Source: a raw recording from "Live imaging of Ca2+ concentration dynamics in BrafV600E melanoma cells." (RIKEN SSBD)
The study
The authors ask what triggers Ca2+ transients in mouse tumour cells, used as a proxy for prostaglandin E2 secretion. They use intravital imaging, whole-mouse bioluminescence and cultured cells given thromboxane receptor agonists.

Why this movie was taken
It is one of a series of 3-minute recordings of parental or Tbxa2r-knockout cells in six dishes, made as medium and then agonists were added in sequence. Here serum-starved BrafV600E mouse melanoma cells lacking the thromboxane A2 receptor express GCaMP6s (wide-field, 40x). The file name says medium only, but this is doubtful: other dishes got 10 nM I-BOP, a receptor agonist, at this step. Addition was probably around the start, but its time is not recorded. Medium was apparently added 9 and 5 min earlier, with no recorded washout. Left: GCaMP6s in grey, brighter when cytosolic Ca2+ rises. Right: dF/F of the same field, black (0) through red and yellow to white (1 or more), relative to each pixel's 20th percentile, with field-wide changes subtracted. Movement and focus shifts also show in dF/F; a rise lasting the whole movie does not. 19 frames, about 10 s apart (4 s exposure), 0 to 180 s; 0.568 µm per pixel; binned and lightly smoothed.

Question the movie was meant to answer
Does Ca2+ change in these receptor-knockout cells after this addition, and if so, when and in which cells?

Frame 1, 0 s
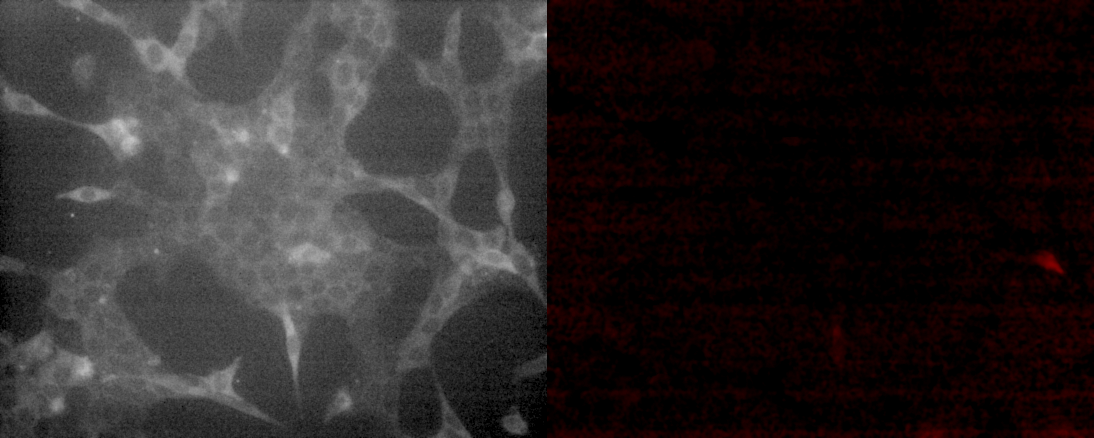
These BrafV600E melanoma cells form a branching network, with packed polygonal cells in sheets and elongated cells bridging the gaps. GCaMP6s reports their Ca2+ mainly from the cytoplasm, so many nuclei look dark inside a brighter rim. In cells generally, the thromboxane A2 receptor couples through Gq to phospholipase C, whose product IP3 releases Ca2+ from the endoplasmic reticulum; pumps then clear it. That Ca2+ can activate cytosolic phospholipase A2, freeing arachidonic acid for prostaglandin E2 synthesis, which is why transients serve as a proxy for secretion. Without Tbxa2r, the cells should not answer I-BOP through this receptor. They keep the downstream machinery, though, so ATP released by the disturbance of an addition, for example, could still raise Ca2+ through purinergic receptors.

At this moment most cells sit near their own baseline, with dF/F close to noise. One cell at a junction of strands near the right edge is modestly above its baseline, probably in a small or fading transient, and an elongated cell below the central sheet shows a much fainter rise. The brightest rounded cells stay dark in dF/F, so their brightness may reflect thickness, reporter level or steadily high Ca2+. One frame cannot tie either rise to the addition.

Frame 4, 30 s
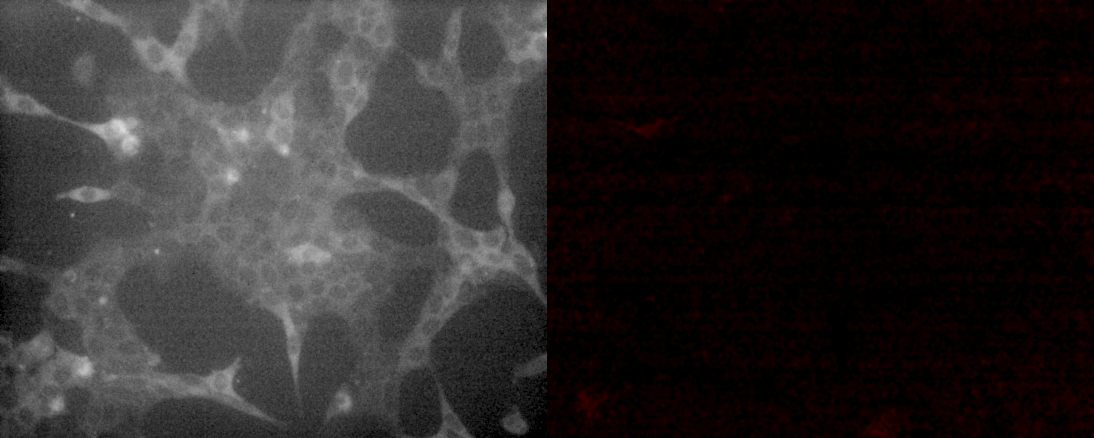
Single cells here raise Ca2+ briefly and then clear it, each at its own time, while most of the network stays at baseline. The cell at the right-hand junction peaks at 10 s, weakens by 20 s and is back in the noise by 30 s, so the earlier signal was a transient caught near its peak. A cell at the fork of the upper-left strand rises faintly at 10 s, is clearest at 20 s and has recovered by 30 s. The far tip of an elongated cell at lower left flashes at 10 s only, with a trace along its process, so a process can signal without its cell body. GCaMP6s typically releases Ca2+ within a few seconds, so the slower falls mostly reflect pumping by SERCA and plasma-membrane pumps.

The neighbours do not follow, which argues against a spreading wave of ATP or IP3. Scattered timing suggests spontaneous IP3-driven release, though uneven sensitivity to the addition remains possible. No population-wide response is evident so far. The faint rise along the process leading to the bright rounded cluster could be slight movement.

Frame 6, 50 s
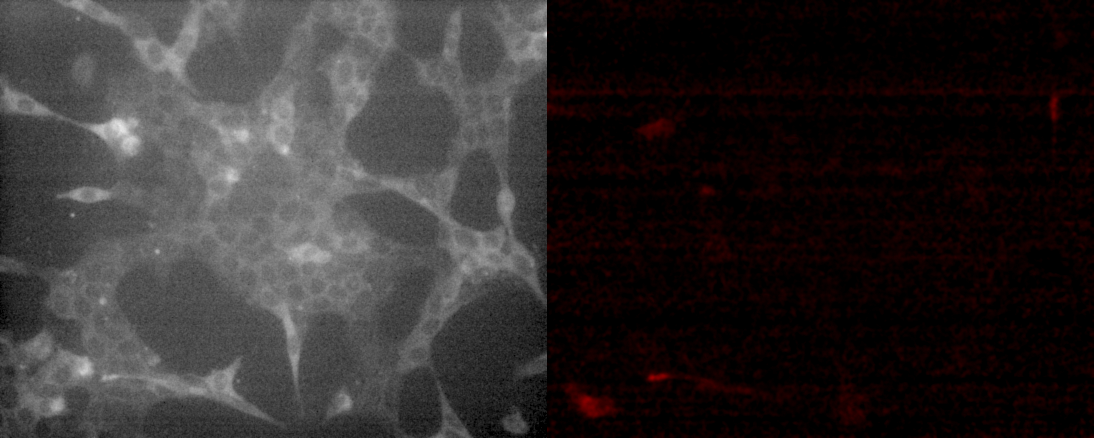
Calcium is now rising locally in a few cells, while most of the network stays at baseline. The elongated cell at lower left, whose tip flashed at 10 s, fires again at that tip by 40 s. By 50 s the tip is stronger and the signal extends toward the cell body, as if IP3-driven or Ca2+-induced release, or entry at the tip, were spreading inward. The repeat at one place suggests a favoured site of release or entry. A cell in the lower-left cluster climbs clearly between 30 and 40 s and stays high at 50 s. The thin process above the right-hand spindle cell brightens only at 50 s, though movement could mimic this in so thin a structure.

The signal at the upper-left rounded cluster has strengthened and reached the cells' edge, making a slow Ca2+ rise more plausible than before, though shape change remains possible.

A small spot near the cluster travels steadily at about 0.5 µm/s, so it is probably material drifting in the medium rather than a Ca2+ event. Staggered onsets in unconnected cells still argue against a population-wide response.

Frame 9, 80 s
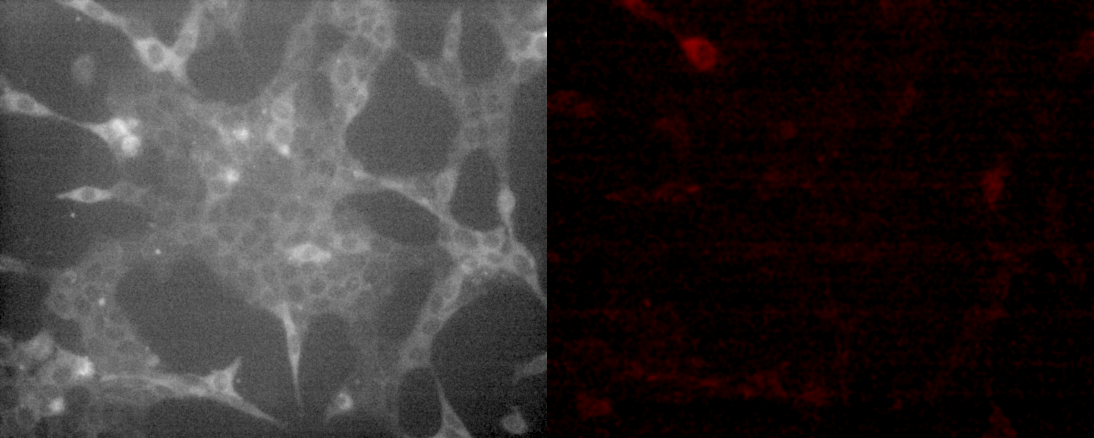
Cells here keep taking turns: earlier transients are being pumped down while others start elsewhere. The lower-left cluster cell fades gradually from 50 to 80 s, and the upper-left rounded cluster also declines, so its signal was probably a slow transient. In the elongated cell, the tip dims by 60 s while weaker signal persists along the process and reaches the cell body by 80 s, consistent with inward spread by regenerative release or diffusion.

At 60 s a curved process just below the rounded cluster lights up and is fading by 70 s, with little signal in any cell body, so the event stays within the process. A packed cell at the top of the field rises just as briefly at 70 s.

The strongest new rise is at the upper-left fork, where the cell that peaked at 20 s brightens again, faintly at 70 s and clearly at 80 s, through its cytoplasm and long process but less over the nucleus. GCaMP6s brightens there with little change in outline, which favours Ca2+ over movement. It is probably cycling between IP3-driven release and store refilling.

The spindle cell below the central sheet rises around 60 s and is fading by 80 s, when a cell in the right-hand strand begins. Most cells remain quiet, without a synchronous response.

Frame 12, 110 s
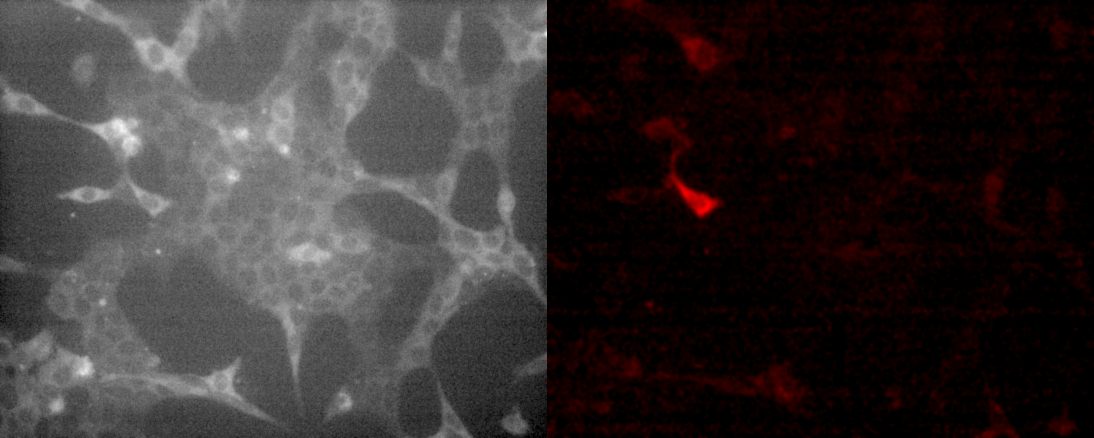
The strongest transient so far now fills a cell just below the upper-left rounded cluster, beside a spindle-shaped neighbour. Its body is at baseline at 100 s; by 110 s the rise fills the body and the process curving up to the cluster. GCaMP6s now reveals a cell barely visible before, too large a change for a small movement. The cell was probably not silent, because the same curved path lit briefly at 60 s. That earlier event may have been a local release that failed to spread, whereas this one became regenerative, probably through IP3 receptors sensitised by Ca2+. Where it began is unresolved: body and process rise within one 10 s step, and the bright spot beside the process at 100 s lies on the path of the small object that has been drifting this way.

The cluster's edge brightens weakly at the same time, perhaps through contact or a shared process, but the adjacent spindle cell barely changes, so any coupling is selective.

The fork cell holds a plateau through 110 s, implying sustained release or entry balancing the pumps. The right-hand strand cell dips at 100 s but is raised again at 110 s, and an isolated cell at the lower right has a weak rise from 90 to 110 s. Most of the sheet stays quiet, so even the strong transient looks like a single-cell event.

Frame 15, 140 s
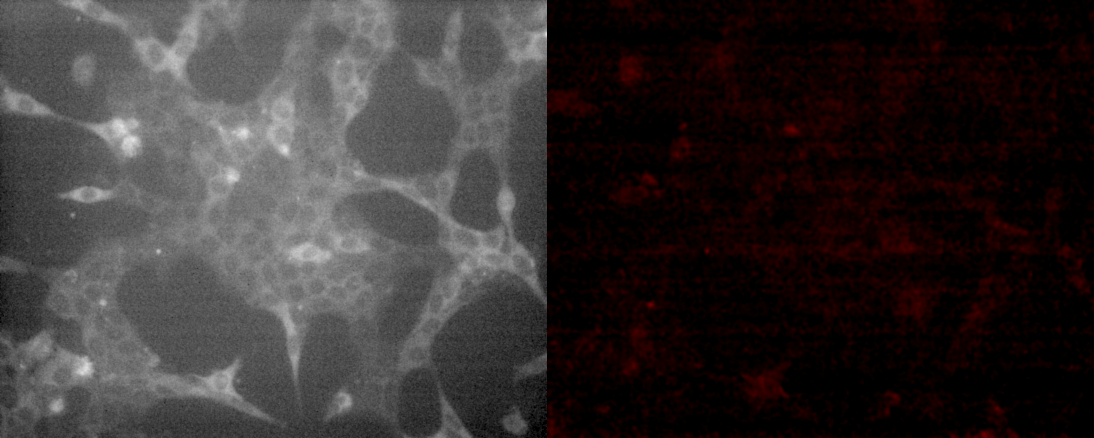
The cell that fired most strongly is now switching its signal off. Ca2+ stays high through its body and process at 120 s, is roughly halved in the body by 130 s, and is near baseline at 140 s, when GCaMP6s again barely shows the cell. A plateau followed by a fall over about 20 s suggests that release or entry kept pace with SERCA and plasma-membrane pumps, then stopped, perhaps as IP3 fell or its receptors inactivated. The rise stood above half its height for roughly 20 to 30 s, so it was a single transient, not a lasting Ca2+ overload.

The cluster's edge had largely faded by 120 s, so whatever linked the two cells did not sustain a response there. The fork cell holds until 120 s, then also recovers, ending a slower transient of about a minute. The lower-left elongated cell keeps a modest rise around its body, weakening by 140 s.

A rounded cell lying alone in the gap beside the fork brightens slowly from 110 s and is still raised at 140 s, a weak, slow rise with no touching neighbour to pass it on, although a focus shift could contribute. A faint cell-sized patch also appears at the sheet's lower right edge at 140 s. Nothing comparable replaces the strong transient, and there is still no population-wide response.

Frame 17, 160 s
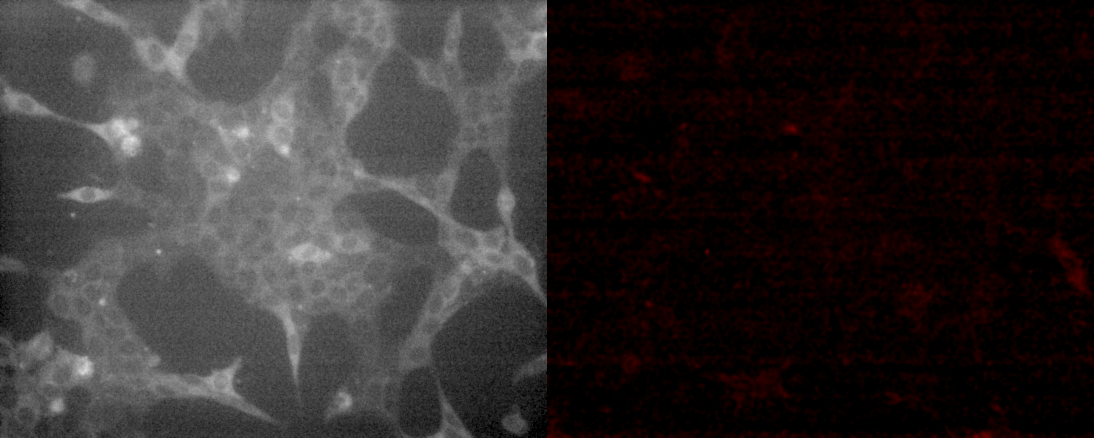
The network is returning towards rest, apart from one small Ca2+ rise in a single cell. That cell, at the right-edge junction, has been faintly above baseline since about 120 s, rises through most of its body by 150 s and holds at 160 s. Its outline barely changes, which favours Ca2+ over movement. The rise is far weaker than the transient at 110 s, suggesting modest IP3-driven release or entry that the pumps nearly balance. It is not the junction cell that was active at 0 s: that cell lies about 12 µm away, on the inner side, and stays at baseline now. Two touching cells have therefore fired more than two minutes apart, each without the other, which argues against tight coupling through gap junctions here.

The other cells along the strand do not follow, so this rise also stays local. Elsewhere pumping probably prevails: the lower-left elongated cell loses part of its remaining signal by 160 s, the rounded cell in the gap beside the fork starts to fall, and the faint rise in the right-hand strand fades. The whole field dims at the same step, so some of the faintest losses may not be Ca2+. These receptor-knockout cells still show no shared response.

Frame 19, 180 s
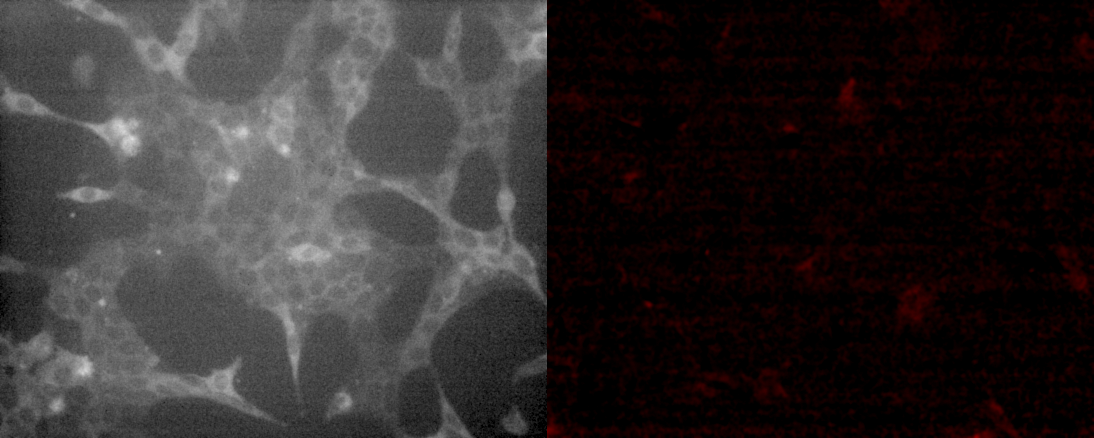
The cells end the recording as they began, with small Ca2+ rises starting in some while others recover. The right-edge junction cell holds its rise through 170 s and has only begun to recover by 180 s, a weak transient lasting at least 30 s. At the upper part of the central sheet, signal appears in a narrow process at 170 s and broadens toward the adjoining cell area by 180 s, perhaps local release spreading inward, although slight movement could contribute. The patch at the sheet's lower right edge, first seen at 140 s and weaker since, strengthens again by 180 s with a cell-sized extent, probably a second modest release. Neighbours do not join either rise.

Over three minutes, these receptor-knockout cells show only scattered, asynchronous transients and no coordinated response. That fits spontaneous IP3-driven activity independent of Tbxa2r. Without a confirmed solution, addition time or parental comparison here, it cannot show that I-BOP was present and ineffective. The whole field, cell-free gaps included, also brightened until 120 s and then dimmed; because that change is subtracted, a shallow shared rise could escape dF/F, as could one already sustained.

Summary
These Tbxa2r-knockout melanoma cells still have working Ca2+ release and clearance: GCaMP6s shows single cells raising cytosolic Ca2+ and pumping it down, probably by IP3-driven release followed by SERCA and plasma-membrane pumps. A right-hand junction cell was already raised at 0 s and recovered by 30 s, and a cell at the upper-left fork peaked at 20 s. The tip of a lower-left elongated cell flashed at 10 s and again at 40–50 s, when signal spread toward its body; a nearby cluster cell began rising between 30 and 40 s. A curved process below the rounded cluster lit alone at 60 s. The fork cell rose again from 70 s and stayed raised until about 120 s. The strongest transient, with dF/F of about a third, filled a cell on that same curved process between 100 and 110 s and was near baseline by 140 s. Weak rises followed in a rounded cell in the gap beside the fork (110–160 s), a second junction cell (clearest 150–170 s) and the central sheet (140 and 170–180 s). Throughout, most cells stayed near baseline, without a shared onset or spreading wave.

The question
Yes, Ca2+ changes, but only in scattered single cells: the right-hand junction at 0–20 s, the fork at 20 s and 70–120 s, the lower-left cells around 50 s, the cell below the rounded cluster at 110–130 s, and weak sheet and junction signals near the end. Timing and cell identity are therefore answered fairly well, but what caused the transients is not. Asynchrony favours spontaneous activity over a population response to the addition, and parental cells recorded before any addition also show isolated single-cell transients. A later recording of this same field, labelled 500 nM I-BOP, again shows scattered transients, a few of them stronger, with several cells active together around 40–70 s, so activity varies between recordings of one field. Whether I-BOP was present here, and whether losing Tbxa2r abolished a response, cannot be decided without the solution identity, addition time and matched parental recordings. A sustained rise, or a shallow one hidden in the subtracted field-wide brightening, could be missed. Nor does each transient mean prostaglandin release: in MDCK cells only about a tenth evoked a detectable PGE2 response in neighbours (PMC10945702). Overall, the movie answers partly.

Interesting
1. Ca2+ can rise in a process without its cell body: at the elongated cell's tip (10 s, then 40–50 s) and in the curved process at 60 s, some 50 s before the whole cell fired there. Processes may concentrate entry channels, receptors or release sites. Moderately confident; thin processes may simply reveal small rises sooner, and overlapping processes are hard to assign. The origin of the strongest transient itself is unresolved, because a drifting object crossed the process at 100 s. Test with faster confocal imaging, Ca2+-free medium and IP3-receptor block.

2. The clearest transients occur in strand and edge cells, rarely in the packed sheet. Crowding or contact may restrain Ca2+ signalling, although in MDCK cells transients became more frequent with density (PMC10945702). Low confidence: few events, and overlapping fluorescence may dilute dF/F in the sheet. Test by counting transients against local density in many fields.

3. The cluster's edge brightened with the strongest cell at 110 s, while the adjacent spindle cell barely changed, and two junction cells about 12 µm apart fired independently. This could mean selective or mostly absent coupling. Low confidence; the process may simply cross the cluster. Test with membrane labelling, gap-junction block and stimulation of one cell.

